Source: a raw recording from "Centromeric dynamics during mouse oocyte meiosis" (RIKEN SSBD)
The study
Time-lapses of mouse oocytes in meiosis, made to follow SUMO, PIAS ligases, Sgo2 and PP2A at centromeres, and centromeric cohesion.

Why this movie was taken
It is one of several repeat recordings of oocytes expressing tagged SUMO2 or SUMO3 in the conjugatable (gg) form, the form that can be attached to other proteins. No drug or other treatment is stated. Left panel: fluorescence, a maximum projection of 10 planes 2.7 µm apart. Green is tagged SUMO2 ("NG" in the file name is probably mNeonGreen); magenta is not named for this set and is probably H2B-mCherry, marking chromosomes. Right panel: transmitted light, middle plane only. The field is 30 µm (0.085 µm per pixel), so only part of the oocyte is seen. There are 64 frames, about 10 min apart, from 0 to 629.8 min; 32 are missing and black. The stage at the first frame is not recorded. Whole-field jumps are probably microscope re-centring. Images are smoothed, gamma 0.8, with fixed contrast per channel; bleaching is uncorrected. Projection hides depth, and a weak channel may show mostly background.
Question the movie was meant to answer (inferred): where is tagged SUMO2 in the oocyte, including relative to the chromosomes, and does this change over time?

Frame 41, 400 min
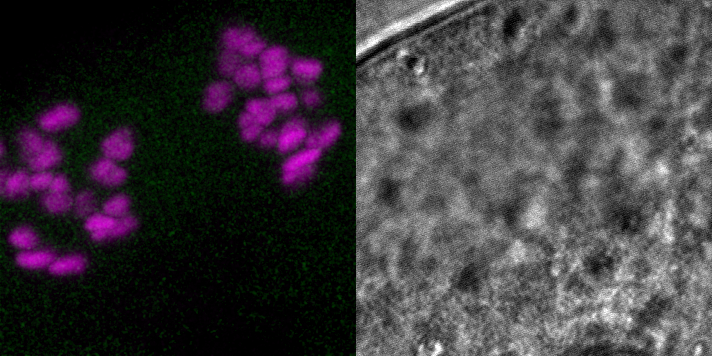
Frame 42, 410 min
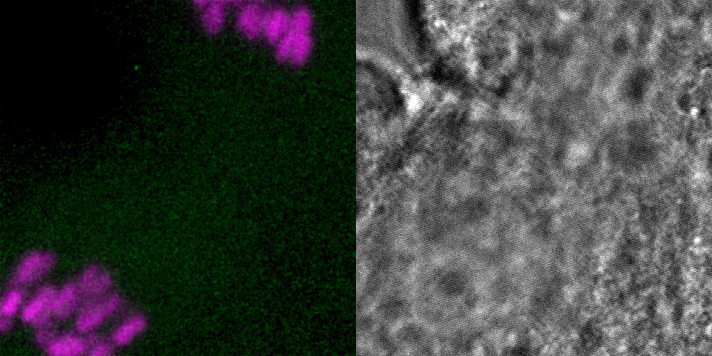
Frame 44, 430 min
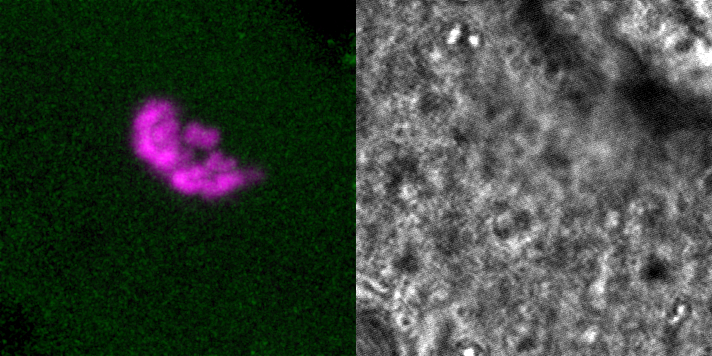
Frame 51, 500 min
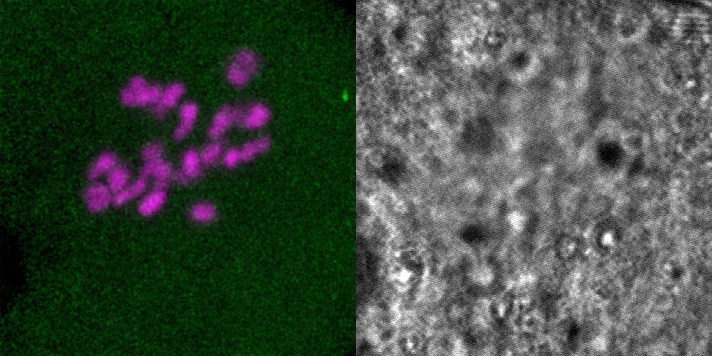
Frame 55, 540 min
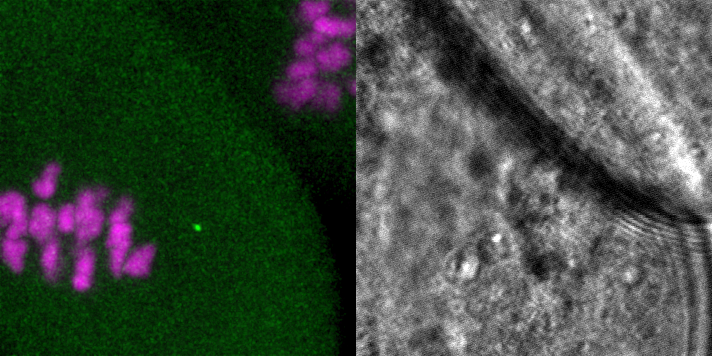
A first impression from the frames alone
SUMO2 returns to chromosomes only while one set is packed between the divisions, and more strongly on one side. Seen: SUMO2 exceeds nearby cytoplasm by roughly 30% at 430 min and 60% at 450 min, strongest along one side. The excess falls under 10% as the set opens at 490 min and is gone at 500 min. Equally bright H2B showed no such excess in prometaphase I, which argues against bleed-through. Known: fixed mouse oocytes have endogenous SUMO-2/3 on anaphase I chromosomes. Inference: low Cdk1 activity may allow a short wave of conjugation or binding, perhaps linked to chromosome clustering that replaces nuclear rebuilding. The one-sidedness could mean a pole-facing or centromere-facing coat. Crowding of a thin constant coat remains possible.

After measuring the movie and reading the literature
SUMO2 brightens on chromosomes between the two divisions
Around the first egg division, the small protein tag SUMO2 builds up on the separated chromosomes and then fades; this was seen in all four SUMO2 eggs examined, and it appears to be the event that the source study was about.

Untested first: there was no centromere marker, non-conjugatable SUMO, free tag or raw stack, so centromere identity, conjugation and cause are inference.

After meiosis I the mouse egg packs its chromosomes briefly, without rebuilding a nucleus, then reopens them for meiosis II. The reader saw tagged SUMO2 return to the packed set at 430-450 min and vanish by 500 min.

The rise and fall are real. Green on chromosomes is 1.23, 1.35 and 1.54 times local cytoplasm at frames 44-46, and 1.07 and 1.00 at frames 50-51. Outlines moved over empty cytoplasm never reach frames 44-46. Equally bright H2B pixels carry at most 0.7 units of excess in the meiosis I frames tested, 4.3 to 7.8 at frames 44-46, and 1.1 at frame 51. Bleed-through or crowding alone would not do that. Projection could blur foci and distort size, but is unlikely to create the rise and fall.

Four of four SUMO2 oocytes show it, one (L9) against an unreliably dark background. The single dividing SUMO3 oocyte rises but falls only partly.

Much of the reader's wording fails. 'One set' is a limit of the field: both sets light up, unequally, where both are visible. 'Only while packed' is wrong: in the main movie the excess returns on open meiosis II chromosomes to 5.0-6.6 units, comparable with the packed set though smaller relative to cytoplasm; signal starts before packing in L13 and L9; and an undivided SUMO3 oocyte climbs from 0.023 to 0.087 per H2B. One-sidedness is seen at frames 45-46; elsewhere it is common but not uniform (15 of 18 set-frames).

Foci stand above noise in L12 and L13, weakly in L9, and in the main movie only at frame 46. The best reading is a transient anaphase/telophase I pool of SUMO2, probably centromere-rich, on top of slower accumulation with time. Low Cdk1 and nuclear-rebuilding ideas are not tested here.

The inferred source, unread, is Ding et al. 2018, 'The post-anaphase SUMO pathway ensures the maintenance of centromeric cohesion through meiosis I-II transition' (reference seen). A later paper cites it for SUMO and PIAS maintaining pericentromeric cohesin after anaphase I; from memory, it reports SUMO2/3 near centromeres at this stage. Endogenous SUMO-2/3 on anaphase I chromosomes is also in print (PMC11496499). This most likely rediscovers the source's central observation: sound, not new.

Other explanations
1. Crowding of a constant thin coat: unlikely as sole cause (about 7%). Excess at matched H2B rises several-fold and falls. A contribution remains possible because maximum projection is non-linear.
2. H2B bleed-through: under 3%. Equally bright H2B has almost no excess in meiosis I in the main movie.
3. Projection, focus or noise: about 4% for the main rise. Null placements do not reach it at f44-46; repeated in other oocytes. L9's local background is unreliable.
4. Non-specific trapping of the tag by packed chromatin: about 10%, untested. Against: L13 f45-46 rises while chromosomes are still separate; L23 rises unpacked.
5. Slow accumulation with rising expression or time: a partial contributor. For: L23, L21 and L9 climb before anaphase, and main climbs again in meiosis II. Against: the falls in main, L12 and L13 occur while cytoplasm rises.
6. Pole-facing coat distinct from centromeres: cannot be separated without a marker.

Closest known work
Nearest opened: PMC11496499 (opened): fixed mouse oocytes, endogenous SUMO-2/3 on chromosomes at pre-MI, MI, anaphase I and MII. Same protein and anaphase I presence; differs in being fixed and untimed, with chromosome signal at MI. Left over beyond it: the live time course of a rise and fall, which the probable source paper most likely already has.
Ding et al. 2018 (no PMC copy found, not opened): probable source.
PMC12436617 (opened, passages): cites Ding 2018 for SUMO/PIAS after anaphase I; no SUMO imaging in the passages read.
PMC8206635 (opened, passages): review; SUMO2 and SUMO3 at centromeric region in MI and MII; no telophase peak in passages read.
PMC9194678 (opened, passages): SUMO at pericentromeric heterochromatin in maturing oocytes; cites Ding 2018 for the MI-MII transition.
PMC6679583 (abstract only): SUMO in C. elegans oocyte segregation.

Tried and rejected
Crowding alone: rejected by excess per H2B and matched-H2B bins. Noise: rejected for f44-46 by shifted-mask null, not for f50-51. Whole-frame masks were contaminated by the bright midbody-like body and were redone per set with it masked. Polarity: 15 of 18 set-frames favour the far half, but they come from 4 oocytes, several sets are cut by the field edge, the midbody was placed by eye, and 3 are equal or reversed (L12 f47 left, L12 f49 right, L9 f52); no consistent polarity claimed. Foci test: positive in L12 and L13, weak in L9, absent in main f44-45; L12's right-hand set is near noise in f47-49. Green clipping makes early main frames (up to 97% zero ring pixels) and L9 f47-52 unreliable. L12 and L13 peak sets touch the field edge, so only part of each set is measured.

